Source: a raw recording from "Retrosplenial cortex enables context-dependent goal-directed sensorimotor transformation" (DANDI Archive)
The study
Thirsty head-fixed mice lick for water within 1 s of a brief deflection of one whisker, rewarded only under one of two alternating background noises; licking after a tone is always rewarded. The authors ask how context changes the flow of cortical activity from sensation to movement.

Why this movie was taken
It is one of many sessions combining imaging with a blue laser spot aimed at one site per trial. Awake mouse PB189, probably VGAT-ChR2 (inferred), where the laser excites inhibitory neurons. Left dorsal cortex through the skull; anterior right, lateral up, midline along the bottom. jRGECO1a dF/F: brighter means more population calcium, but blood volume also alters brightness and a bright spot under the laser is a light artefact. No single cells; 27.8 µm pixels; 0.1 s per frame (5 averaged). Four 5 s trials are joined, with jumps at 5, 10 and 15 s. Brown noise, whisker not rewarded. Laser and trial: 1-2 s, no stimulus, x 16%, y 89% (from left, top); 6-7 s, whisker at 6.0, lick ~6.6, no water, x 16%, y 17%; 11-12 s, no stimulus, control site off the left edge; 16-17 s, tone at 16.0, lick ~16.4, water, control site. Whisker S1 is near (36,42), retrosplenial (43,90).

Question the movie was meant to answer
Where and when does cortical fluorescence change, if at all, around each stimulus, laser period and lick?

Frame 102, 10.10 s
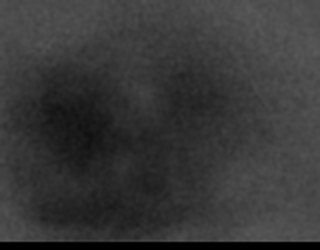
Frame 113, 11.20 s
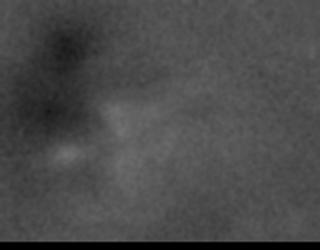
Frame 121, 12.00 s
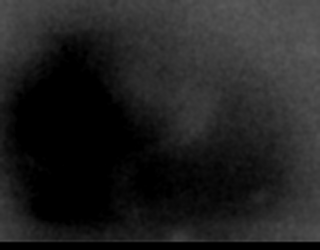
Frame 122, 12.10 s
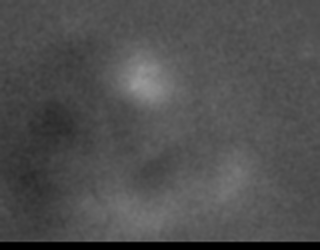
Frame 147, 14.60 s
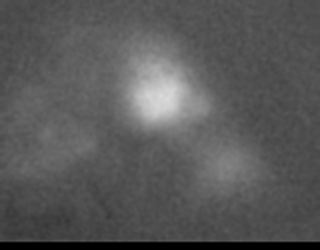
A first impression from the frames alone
Control light outside the field accompanies a sustained posterolateral low that ends with the light. Seen: a new lateral low forms at 11.1-11.2 s, holds to 11.9 s and steps up at 12.1 s. The posterior low was already present. The notes record the same dip in other off-field periods of jRGECO1a mice but not in tdTomato. Inference: scattered light may recruit inhibitory cells at the edge, or the visible flash may suppress visual and lateral cortex. Either would mean the control site is not a neutral comparison.

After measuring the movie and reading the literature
Off-brain control light dims auditory and visual cortex
In seven of seven trials, in two mice, a blue laser parked just outside the imaged field as a "no effect" control was accompanied by a fall in signal over the auditory part of the cortex that began within about a tenth of a second and ended with the light, so in these mice the control did not leave the cortex untouched; why is not settled.

The cause could not be settled, and the tests that would settle it (opsin-free jRGECO1a mice with off-field light, a shield, a masking light, light-free trials) cannot be run on these files. The observation itself holds.

When the laser came on at its control position, a low appeared over the auditory area of PB189 within 0.1-0.2 s, held for the second of light and lifted at its end. The posterior low was already there and only deepened, by an amount it also reaches spontaneously. The frame at 12.0 s is a brief cortex-wide dip, the darkest of the clip, so the 12.1 s jump exaggerates the offset; measured before that frame the auditory step is still nearly 3%.

It repeats. The auditory patch fell in 7 of 7 off-field trials (two mice, three sessions) and rose at offset in 7 of 7; the visual patch fell in 6 of 7. Whisker S1 and retrosplenial cortex did not differ from sham. The fall was absent in 3 of 3 tdTomato trials and at 2 of 2 no-laser cues in PB189. It is weaker against the brain mean in two trials, and a tone masks its first 0.3 s in one. It is too fast for blood and of the wrong sign for jRGECO1a photoactivation.

Two causes remain close. A small bright spot, probably in V1, appears at nearly the same place with 5 of 5 lateral on-field lasers and, weakly to clearly, in 7 of 7 off-field trials. A spot that stays put while the laser moves suggests that the mouse sees the light. The local auditory dip was missing in both medial-laser trials, which also lacked the spot: this favours vision, or simply distance. For inhibition through the opsin speak an auditory dip that already beats sham in the first 0.1 s bin, an S1 laser about 2.3 mm away that gives a like fall without the spot, and the known spread and rebound of photoinhibition. Against it, the dip is not deepest at the edge and the genotype is inferred. I give opsin-driven inhibition 0.5 and vision 0.37.

The paper treats these trials as non-stimulated and compares against them. Its opsin-free calcium control covers lasers on wS1 and wM1/2, not the off-field beam. No passage I read reports the dip, though Fig 4C may show it. Spread of photoinhibition (PMC6892606) and visual responses to optogenetic light (PMC11543908) are known; a control beam meant to miss the brain yet accompanied by suppression was not found in print. No behavioural effect was tested, and nothing here extends beyond two mice.

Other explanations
1. Visible flash: the mouse sees the light, a V1 spot is excited and its surround and auditory cortex are suppressed (about 0.37 as main cause; some visual response coexisting about 0.8). For: spot at nearly fixed place in 5/5 lateral lasers and off-field; auditory local dip tends to go with it. Against: S1 laser 38,46 gave an auditory dip with no spot; two off-field trials had a clear auditory fall with a very weak spot (other2 at 1 s, other6 at 6 s); dip within 0.1 s is early for vision (PMC11543908 reports about 122 ms for 473 nm inside cortex, a check, a weaker stimulus route); no print found of so strong an auditory effect.
2. Light reaches midbrain or cerebellum behind the cortex (about 0.06): posterior site and two foci; no direct evidence.
3. Optics or jRGECO1a photophysics (about 0.02): wrong sign, frames interleaved with pulses, overshoot, tdTomato 0/3. The tdTomato edge columns were clipped at black, so the edge itself was not tested.
4. Blood (about 0.02): too fast. No haemodynamic correction was made, so late parts may include it.
5. Spontaneous change (about 0.02 for the auditory dip): sham windows reach -1.2 in 0-2%. The visual deepening in this one trial, and the 12.0 s frame, may well be spontaneous.
6. Trial-time expectation or arrest (about 0.01): 0/2 at no-laser cues, one mouse.
Processing: subtracting a fixed 25th percentile per pixel cannot make a step; averaging 5 frames blurs timing to 0.1 s; trial joins lie 1 s before each light and all baselines stay within a trial; clipping at black can only hide depth. Choice of excerpt (4 trials a session, not chosen at random by me) could inflate the size, but not easily 7/7.

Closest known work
Nearest: PMC6892606 (opened): VGAT-ChR2 photoinhibition spreads past the light, with a long light tail and rebound. Same: suppression away from the beam, overshoot. Differs: beam on cortex, spikes. Left as new: suppression during a beam that was meant to miss the brain and serve as control.
PMC11543908 (opened): 473-637 nm in opsin-free mice excites visual cortex, 473 nm effect abolished by ambient light. Differs: fibre in cortex, darkness, excitation only.
PMC4686123 (opened): retinal activation by red light causes a behavioural artefact; no significant effect of 473 nm.
PMC8457825 (opened): heterogeneous off-target effects in monkey V1 at about 0.3 mm.
PMC12369306 (abstract only): rebound after optogenetic inhibition in V1.
PMC13313688 (source, opened): uses the site as neutral control.
Searches 17-20, 22, 23, 29, 30, 32 found no paper on suppression by an off-brain control beam.

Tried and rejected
Whisker S1 and RSC as dip sites: no different from sham. Left-edge light glow: none; edge darkens. z-score minima failed (NaN at the black border); profiles used. Distance decay: not monotonic at y 20%. Order of dip and V1 spot: not established. My earlier argument that several lateral lick trials spared the auditory area is withdrawn: in the 3 trials where it rose (16,17; 27,17; 16,31) the laser spot lies on or beside the patch. Medial lasers as a pure visual control: inconclusive, V1 may itself be silenced and one trial carried a tone; with 16,89 the raw auditory fall was -1.12 but less than the brain mean. Step at 12.1 s as pure light offset: rejected.

